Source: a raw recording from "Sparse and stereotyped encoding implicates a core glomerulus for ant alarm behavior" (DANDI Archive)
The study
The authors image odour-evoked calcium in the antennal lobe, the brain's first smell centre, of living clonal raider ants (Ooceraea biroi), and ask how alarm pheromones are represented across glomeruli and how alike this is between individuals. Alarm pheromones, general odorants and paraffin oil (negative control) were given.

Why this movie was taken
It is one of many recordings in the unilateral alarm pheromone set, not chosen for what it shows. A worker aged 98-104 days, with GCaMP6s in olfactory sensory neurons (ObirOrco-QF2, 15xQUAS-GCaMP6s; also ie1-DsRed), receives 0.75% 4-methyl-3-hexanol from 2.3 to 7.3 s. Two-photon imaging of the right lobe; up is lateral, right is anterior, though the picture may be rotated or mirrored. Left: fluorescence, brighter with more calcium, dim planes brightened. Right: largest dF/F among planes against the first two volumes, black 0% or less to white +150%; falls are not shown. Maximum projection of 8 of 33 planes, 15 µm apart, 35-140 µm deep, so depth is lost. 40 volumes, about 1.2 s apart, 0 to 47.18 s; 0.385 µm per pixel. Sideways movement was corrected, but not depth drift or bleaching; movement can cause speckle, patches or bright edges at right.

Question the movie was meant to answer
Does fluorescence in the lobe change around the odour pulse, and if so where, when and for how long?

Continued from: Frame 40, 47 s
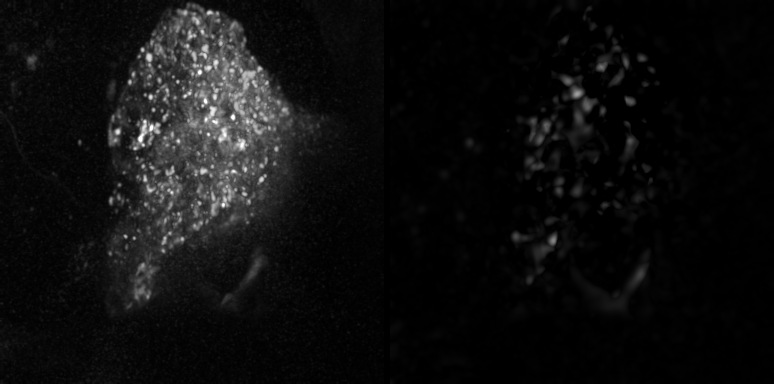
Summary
Orco-positive sensory neurons carry odour information from the antenna to the antennal lobe, where, as in other insects, axons sharing a receptor probably converge on one glomerulus. GCaMP6s here reports calcium in those axons, not the lobe's output. At 0 s the lobe was at rest, its neuropil filled with bright puncta and a few rings. From 2-5 s it probably shifted in depth, scattering small rises through the neuropil. A central crescent rose to 40-47% at 6-8 s and halved by 12 s. A patch anterior and medial to it appeared at 7 s, reached about 80% at 10 s, was still near 70% at 15-16 s and fell below 20% by 21 s. A posterior-edge cluster also rose from 2-4 s but never decayed. The lobe moved repeatedly and unevenly, as rings and puncta exchanged and broad speckle came and went. After 8 s it came nearest its baseline depth at 29 s, was displaced again by 36 s, and was still off baseline at 47 s. Most late rises appeared, vanished and returned too abruptly for calcium clearance alone.

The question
The movie answers partly. Fluorescence changes around the pulse, but only a few places are plausible sensory responses. The best is the anterior-medial site, from 7 s to about 20 s: it kept its place through several displacements and was brighter than in later volumes at similar depth. In another recording of this ant with the same odour, the strongest rise lies within about 4 µm of it, and two other ants have their strongest rise in a corresponding part of the lobe. The crescent, from 5 to about 11 s, is the next best. The posterior cluster is weak: it was as bright at 29 s as at 8 s, later volumes at similar depth match it, and it splits and regroups with the tissue. Widespread rises at 5, 11, 36 and 47 s coincide with rearranged axon structures and are mostly movement. So few sites fits the sparse alarm-pheromone responses found in other work [PMC11265976]. Exact durations, glomerular identity and any inhibition cannot be judged, because depth is projected, movement modulates every site and falls are hidden. Without a paraffin oil comparison, odour specificity is untested.

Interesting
1. The lobe appears to deform, and its movement begins almost as the odour valve opens. The pheromone need not be the trigger: in another recording of this ant the lobe already shifts before the odour. Muscle contraction or haemolymph pumping is a guess. I am fairly sure of the movement but unsure of its cause. Longer baselines, paraffin oil trials and simultaneous video of the ant would test this.

2. Sensory axons show bright puncta and rings at rest, and some rings return with little dF/F, as at 42 s. The rings could be glomerular rims, since honeybee sensory axons branch mainly in the outer part of glomeruli [PMC4148592]. The puncta may be swellings; age alone is a poor explanation, as total lobe GCaMP6s did not differ between young and older workers [PMC11265976]. I am moderately sure the signal is not odour-driven. Synapsin staining and a calcium-insensitive fluorophore would help.

3. A slender structure outside the lobe forks, bends and recovers partly independently of it. A similar structure lies in the same place in another ant, so it is probably normal anatomy rather than damage. It may be a trachea, nerve or muscle fibre; its identity is a guess. Anatomical labelling and imaging of ants without GCaMP6s would show what it is and whether its fluorescence is intrinsic.

